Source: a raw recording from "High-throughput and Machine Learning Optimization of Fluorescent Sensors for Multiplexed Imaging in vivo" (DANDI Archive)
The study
The project optimizes genetically encoded calcium sensors and tests how well they report neuronal activity in living mice. Neurons in primary visual cortex express one green or red sensor, and several fields and depths per mouse are filmed by two-photon microscopy, during spontaneous activity (green) or drifting-grating stimulation (red).

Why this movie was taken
It is one of many such recordings, not chosen for what it shows, and may be uneventful. Mouse C3 (about 90 days old; file name says control group), imaging site 2, field 4, excitation 1100 nm. Neurons express jRCaMP1b, a red sensor that brightens as calcium rises with firing. Left: fluorescence in gray, fixed contrast. Right: change from baseline (dF/F) in the same field, -3.1% (black) to +11.2% (white), against each pixel's 25th percentile in this clip; its fine flickering grain is noise. The clip is a 59.6 s excerpt (raw frames 1090-2889 of 9640, 30 per s), 12 raw frames averaged into each of 150 frames, about 0.4 s apart; the right panel is also smoothed in space and over 3 frames, so brief events are blunted. No motion or bleaching correction. Grating times and directions, and the scale, are not given.

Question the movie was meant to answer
Does jRCaMP1b fluorescence change in this field during visual stimulation, and if so where and when?

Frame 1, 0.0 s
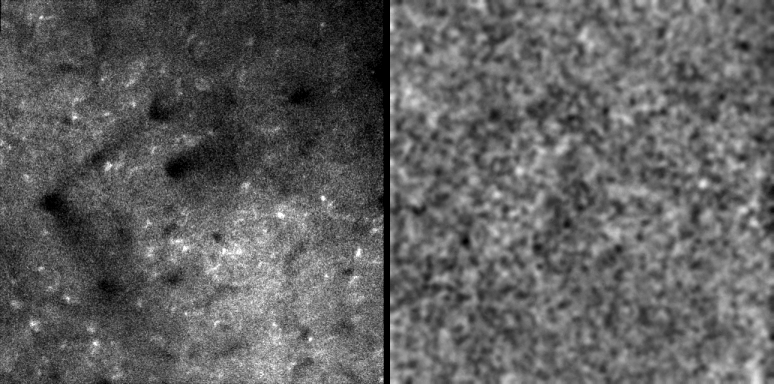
Neurons of mouse primary visual cortex fill this field with jRCaMP1b, most of it apparently in neuropil, the mesh of dendrites and axons. Pale rings of cell-body size lie within the mesh, dark where the nucleus excludes the sensor, but they barely rise above the surrounding glow. The fine bright specks could be processes or boutons seen end-on, or autofluorescent granules; clumped sensor is less expected, since bright puncta were found in neurons with jRGECO1a but not jRCaMP1a/b (PMC4846379). Blood vessels carry no sensor and absorb light, so they probably account for the dark spots and the bent dark band linking several of them. The weaker glow toward one corner may reflect vessels above or uneven expression.

When a V1 neuron fires, voltage-gated channels admit calcium, which binds the sensor's calmodulin domain and brightens its red fluorophore; pumps and buffers then clear it. In other work most V1 neurons can be driven by drifting gratings and jRCaMP1b signals halve about 0.5 s after the grating ends (PMC4846379), so sustained firing should show better than single spikes.

At this moment the tissue is not at rest: dF/F already averages about 3% above baseline across the whole field, with no cell-shaped patch standing out. Shared activity in the neuropil is the likeliest reading, though a single moment cannot show its cause.

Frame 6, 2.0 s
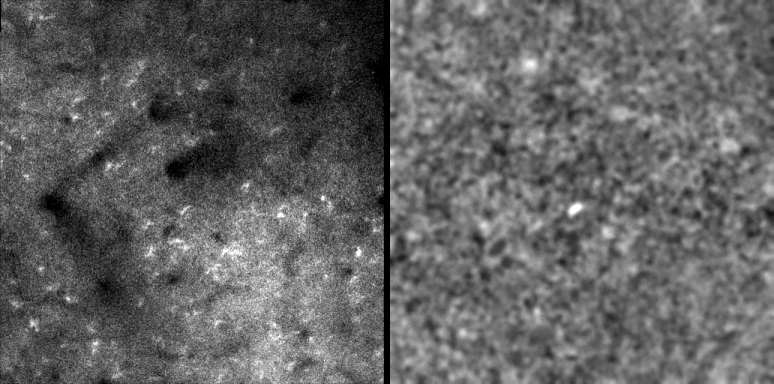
The neuropil is probably answering a shared drive: its fluorescence climbs across the whole field to about 5% above the quiet level by 0.8 s, then eases to about 3.5% by 2.0 s. Spikes and synaptic input pooled over many axons and dendrites would raise calcium this way, with an early peak that adapts. In other work V1 neuropil responds reliably to moving gratings (PMC5519560), so a grating may just have started, though its timing is unknown.

A small piece of neuropil has also taken up calcium on its own account. One short, elongated structure, narrower than a cell body, brightens faintly at 1.2 s, then passes the top of the dF/F range (+11.2%) by 1.6 s and stays there at 2.0 s, with a matching bright streak in the raw fluorescence. It is probably a stretch of dendrite or axon. Calcium could enter through voltage-gated channels as spikes arrive or, in a dendrite, through NMDA receptors. Tissue movement is less likely, since the field stays in register and no dark partner appears, though local focus drift remains possible.

A rounder, weaker patch nearer the vessel-shaded edge persists from 1.2 s. It coincides with one of the pale rings, so it is probably a cell body firing above its surroundings.

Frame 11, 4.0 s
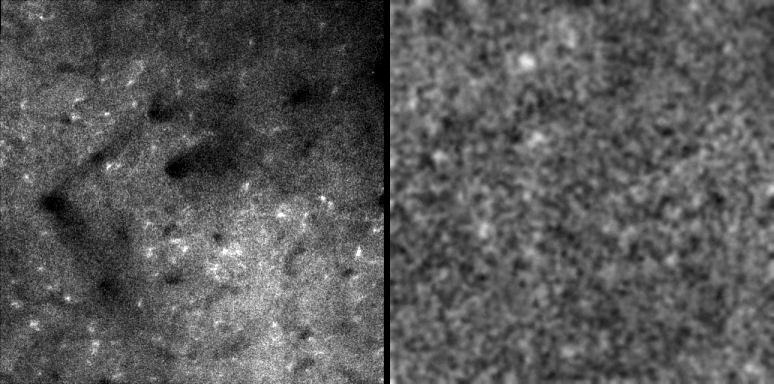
The small elongated piece of neuropil returns to baseline, and quickly. It still exceeds the dF/F range at 2.4 s, is much weaker at 2.8 s and has gone by 3.2 s, with the raw streak no longer visible at 4.0 s. Its real brightening lasted only about 1.6 s. That speed is no strong objection to calcium: jRCaMP1b signals in V1 cell bodies halve in about 0.5 s once a grating stops (PMC4846379), and a thin process, with much membrane for its volume, can clear calcium faster. A momentary local focus shift or a passing fluorescent particle cannot be excluded.

The rounder patch, probably a cell body, dips slightly around 2.8-3.2 s and is clearer again at 4.0 s, so it stays active for most of this time. It lies near an oblique row of bright specks. A second spot, strongest from 3.2 to 4.0 s, is less certain.

The neuropil as a whole keeps its calcium raised, holding a plateau about 3-3.5% above the quiet level until 3.6 s and only beginning to slip at 4.0 s. Such a level, evenly shared across the field, fits sustained pooled firing, as a grating lasting several seconds would produce.

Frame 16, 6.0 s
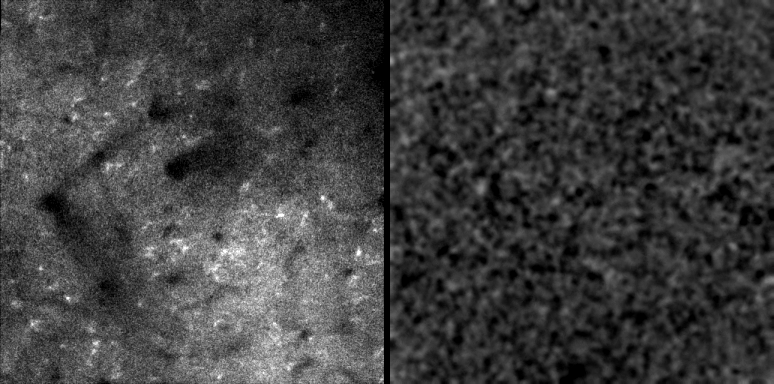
The neuropil is probably settling from a shared, modest calcium elevation. Fluorescence slips from about 3.4% above the quiet level at 3.6 s to slightly below it at 6.0 s, falling together in all parts of the field. The fall starts about 4 s after the opening climb. Published jRCaMP1b experiments in V1 used gratings lasting exactly 4 s, separated by 4 s of gray screen (PMC4846379), so the end of a grating is a natural explanation: fewer spikes in many local and incoming axons, pumps clearing calcium, and the sensor unbinding it over about half a second or more. The stimulus times are not given, so this remains an inference; a blood-volume change, slight focus shift or laser drift could also dim everything together.

The rounder patch, probably a cell body, stays brighter than its surroundings to 4.8 s and is lost by 5.2 s, while a neighbour peaks around 4.4-4.8 s and then fades. Both go quiet as the neuropil does, as cells and processes sharing the same drive would.

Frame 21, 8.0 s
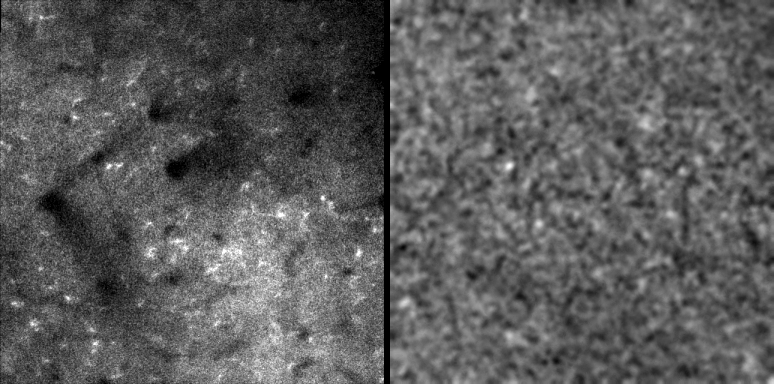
The neuropil takes up calcium again, in two steps. A small rise of about 1% at 6.8 s, stronger in the half with the linked vessels, has largely subsided by 7.6 s; then fluorescence jumps by about 3% across the whole field within one 0.4 s step at 8.0 s. The first may be a brief spontaneous fluctuation. The second comes 8 s after the opening climb, as a repeated grating would if each lasted 4 s with 4 s of gray between (PMC4846379), and pooled synaptic input and firing could produce it. The renewed rise argues against bleaching as the cause of the earlier fall.

Three pinpoint structures brighten more strongly, and not together. One near the bright central neuropil appears at 6.8 s and is weaker but still present at 8.0 s; one at the field's edge fades by then; a third, beside the vessel band, emerges at 7.2 s and persists. They coincide with existing specks and start before the main jump, so they may be boutons or small processes active spontaneously. However, dark lines appear along vessel margins at 6.8-7.6 s, making slight local tissue movement or vessel-diameter change an alternative. No cell body clearly responds yet.

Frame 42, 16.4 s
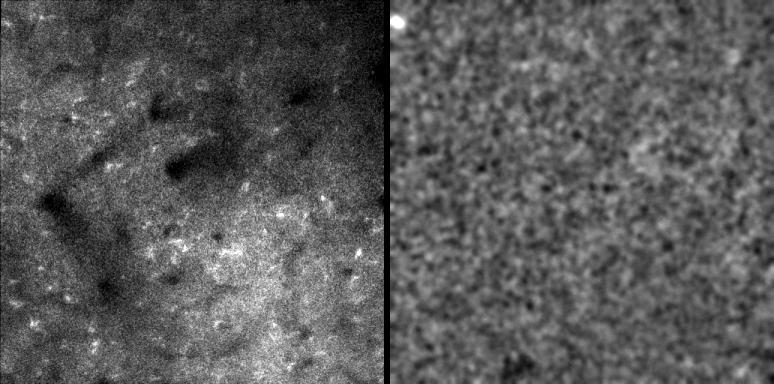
The neuropil goes through another full swing, consistent with shared calcium rising, adapting, clearing and rising again. Fluorescence peaks near 4.8% at 8.4-8.8 s, eases to 2.5% by 11.6 s, drops steeply around 12 s and stays low to 15.6 s apart from a brief blip at 14.8 s, then steps up again from 16.0 s. The rises are now 8 s apart and each raised phase lasts about 4 s, the timing of gratings alternating with gray in published V1 work (PMC4846379). Slow vessel oscillations near 0.1 Hz would not be expected to switch so squarely, and in other work gratings made a calcium-insensitive protein dimmer, not brighter (PMC12119086).

The probable cell body near the vessel-shaded edge brightens above its surroundings again, at about 9-12 s. A second pale ring, beyond the vessels, does so from 8.0 to 12.0 s, probably another visually driven neuron. A speck bordering the bright central neuropil strengthens from 8.0 to about 11 s and fades by 12.4 s, plausibly a bouton or dendritic piece; the speck beside the vessel band is gone by 9.6 s.

A corner structure of about cell-body size switches on at 16.0 s with the new rise and exceeds the dF/F range at 16.4 s. The field stays in register, so calcium entry is likelier than movement.

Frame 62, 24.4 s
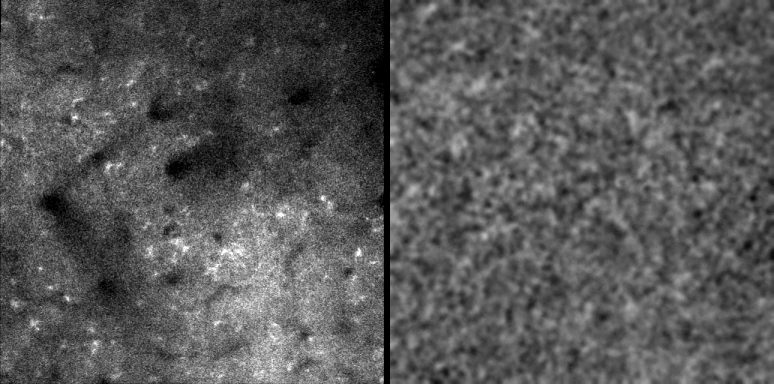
The neuropil goes through a third shared swing, a calcium rise held for about 4 s that clears and then returns. Fluorescence holds a flat plateau about 3.4% above the quiet level at 16.4-19.6 s, drops around 20 s, slightly earlier near the vessel-rich upper tissue, stays low at 21.2-23.6 s, then steps up again at 24 s. The rises now come at close to 8, 16 and 24 s, as gratings and gray screen alternating every 4 s would pace them. After the plateau breaks, most of the signal is gone within about 1 s, in keeping with the half-decay near 0.5 s measured for jRCaMP1b in V1 (PMC4846379). Small blood-volume, focus or laser changes remain possible but would not by themselves explain such timing.

The corner structure follows the same phase: it stays about 15-20% or more above its own baseline to 18.4 s, weakens at 19.2 s and is gone by 20.4 s. A neuron or large dendrite driven by this particular grating is the likeliest reading, since it did not join the two earlier swings. The probable cell body near the vessel-shaded edge is also raised, more weakly, at 17-18 s. Two specks in the bright neuropil appear around 17.2-17.6 s; one mostly fades, while the other lasts to about 20.4 s, consistent with active boutons or dendritic pieces.

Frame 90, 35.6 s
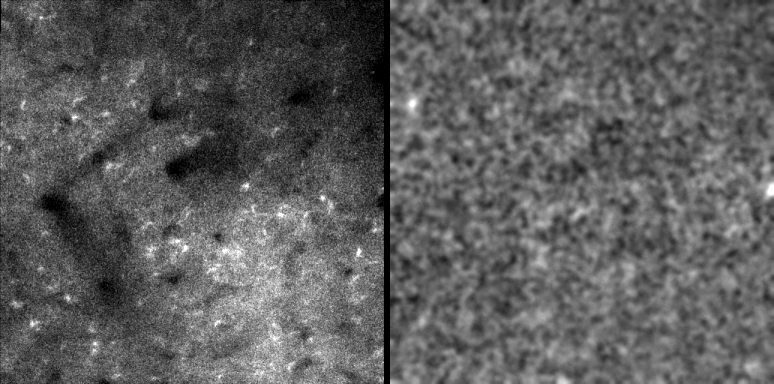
The neuropil passes through a fourth shared swing and begins a fifth, the strongest so far. Fluorescence is raised at 24.8-27.6 s, falls across the whole field around 28 s, stays low from 29.2 to about 30.8 s, rebounds from 31.2 s to about 5.5% at 32.4 s, then partly subsides with a second shoulder near 35 s. Rises remain about 8 s apart and falls follow about 4 s later, so repeated gratings driving pooled firing in axons and dendrites are the best explanation, though no stimulus record confirms it. The quick, nearly uniform falls do not argue against calcium, because jRCaMP1b signals in V1 halve in about 0.5 s after a grating stops (PMC4846379).

A soft, cell-body-sized patch near the upper vessels is raised from 24.4 to 28.0 s, matching the fourth swing, and may be a neuron slightly out of focus. Individual processes keep their own timing within the raised phases. A speck below the bright neuropil flares at 27.6 s and is gone by 28.8 s. Another bordering that neuropil is active at 33.2-35 s, one near the vessel-rich edge persists from 32 s and strengthens at 35.2-35.6 s, and one on the opposite edge is brightest from 34.4 s. These are probably boutons or dendritic pieces; local focus drift remains possible for structures on the field's borders.

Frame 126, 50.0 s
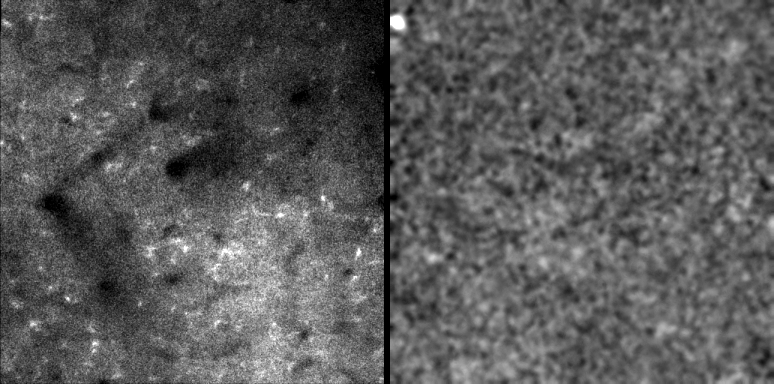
The neuropil passes through two more lows, with one long calcium elevation between them. The shared signal collapses around 36 s, lies flat and low from 36.8 to 39.6 s, steps up at 40 s to about 5% at 41.2 s, stays high to 43.6 s, then drops around 44 s and is low until 47.6 s before jumping again at 48 s. The pattern still switches about every 4 s, as gratings alternating with gray would drive it. Each fall is largely complete in about a second, which the half-decay of jRCaMP1b, near 0.5 s in V1 (PMC4846379), allows. Dark vessel shadows gain far fewer counts than bright neuropil, so evenly spread stray screen light cannot be the main source.

Some processes fire outside the shared elevation. A compact speck below the bright neuropil flares alone at 37.6-38.8 s and again at 46.0-46.8 s, in both lows, probably spontaneous calcium entry in a bouton or dendrite. One short process beside the oblique row of specks lights up at 44.0 s, is faint at 44.8 s, and stands out again at 46.0 s before disappearing by 47.2 s.

Other structures follow the raised phases. A pale ring near one edge brightens at 40.4-43.2 s, probably a cell body. The corner structure, now silent for several swings, switches on again at 48.0-48.4 s and exceeds the range at 48.8-50.0 s, consistent with a neuron or dendrite tuned to some gratings.

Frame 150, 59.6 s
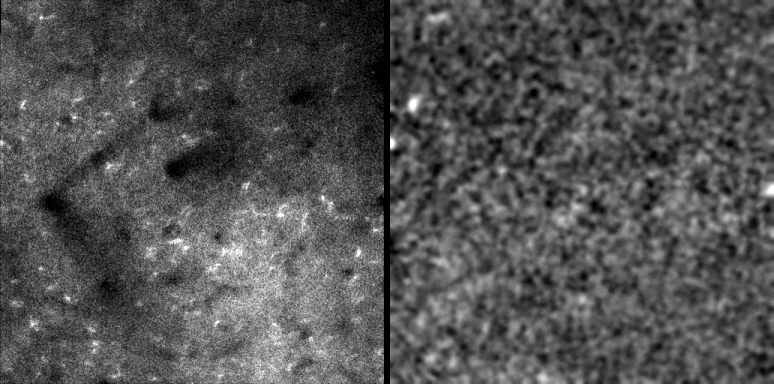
The neuropil completes one elevation and enters another, each less steady than before. Fluorescence is raised to 52.0 s with a second bump near 51.6 s, falls around 52.2 s to near its quiet level at 52.8-53.6 s, and lifts briefly at 54.4-54.8 s. It then rises at 56 s to about 4.7% at 56.8 s and subsides. The main fall and rise keep the 4 s alternation, as repeated gratings would. The bump at 54.4 s falls in the expected gray period, so it is probably spontaneous.

The corner structure stays bright to 52.0 s and goes dark with the neuropil. It has therefore been active for about 4 s in two swings 32 s apart and in none of the others, the behaviour expected of a neuron or dendrite that prefers certain gratings. Small processes act more freely. A short slanting piece bordering the bright neuropil lights up at 54.8 s and is gone by 56.4 s; it lies along the streak that flared at 1.6 s, which reappears at 58.4 s, so this is a resident process that fires repeatedly, not a passing particle. Two neighbouring specks flare together at 58.0 s, perhaps boutons or spines on one process. Near the vessel-rich side, a speck brightens at 59.2-59.6 s, probably local calcium entry. The opposite-edge spot is bright from 56.8 s to the end; no clear dark partner appears, so movement is not shown.

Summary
V1 neurons fill this field with jRCaMP1b, mainly in the neuropil of axons and dendrites, with pale ring-shaped cell bodies within it. Firing admits calcium, which brightens the sensor until pumps clear it and the sensor unbinds. Almost the whole neuropil rose and fell together by 4-6%, rising near 0, 8, 16, 24, 31.5, 40, 48 and 56 s and falling about 4 s later each time. The falls, largely complete in about a second, suit the 0.5 s half-decay reported for jRCaMP1b in V1 (PMC4846379). Pooled visually driven activity is the best explanation.

A few cell-body-sized structures brightened with this cycle, some in most early swings and some only once or twice. Smaller structures, probably boutons or dendritic pieces, brightened for about 1-4 s, some outside the raised phases, as at 38 and 46 s. Two specks at opposite sides of the field were bright together at 35.6 and 59.6 s, but one was also bright alone near 46 and 52 s, so a shared focus change is not needed.

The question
Yes, jRCaMP1b fluorescence changes, very probably with the gratings, though no stimulus record in this movie proves it. The neuropil changes field-wide in an 8.0 s cycle of about 4 s high and 4 s low. A published study of these sensors used 4 s gray and then 4 s grating, 40 trials in 320 s (PMC4846379), and this recording lasts 321 s. Two other fields of this mouse rise at nearly the same point of the cycle counted from the start of their recordings. The gain is smallest in dark vessel shadows, so evenly added screen light is not the main source, and gratings dimmed a calcium-insensitive protein in other work (PMC12119086). Laser changes are not strictly excluded.

Locally, a ring-shaped cell body near the vessel-shaded edge joined the first swings, most clearly at 1-5 and 9-12 s; another responded at 8-12 s; a corner structure was on at 16.0-19.6 and 48.0-52.0 s. Bright local patches were commoner in the raised phases than in the low ones (26 against 7). Directions are unknown, so preference cannot be assigned.

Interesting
1. The neuropil switches every 4 s, with brief extra rises at 6.8, 14.8 and 54.4 s in the low phases, perhaps spontaneous activity or arousal. I am confident of the rhythm and fairly confident it is visual. Aligning it to grating times and recording a calcium-insensitive red protein would settle this.

2. The corner structure responded in two swings 32 s, or four presentations, apart and in no others. If the gratings stepped through eight directions in order, those would be opposite directions of one orientation, as an orientation-tuned neuron would prefer. The order is unknown, so this is a guess; the full recording, with about five repeats of each direction, could test it.

3. Some processes fire without the neuropil, as at 38 and 46 s, and the streak at 1.6 s returned at 54.8 and 58.4 s. They could be axons from elsewhere or dendrites with local synaptic calcium entry. My confidence is moderate that these signals are local, low about their origin. Sparse labelling with tracing, or glutamate imaging alongside calcium, could identify them.

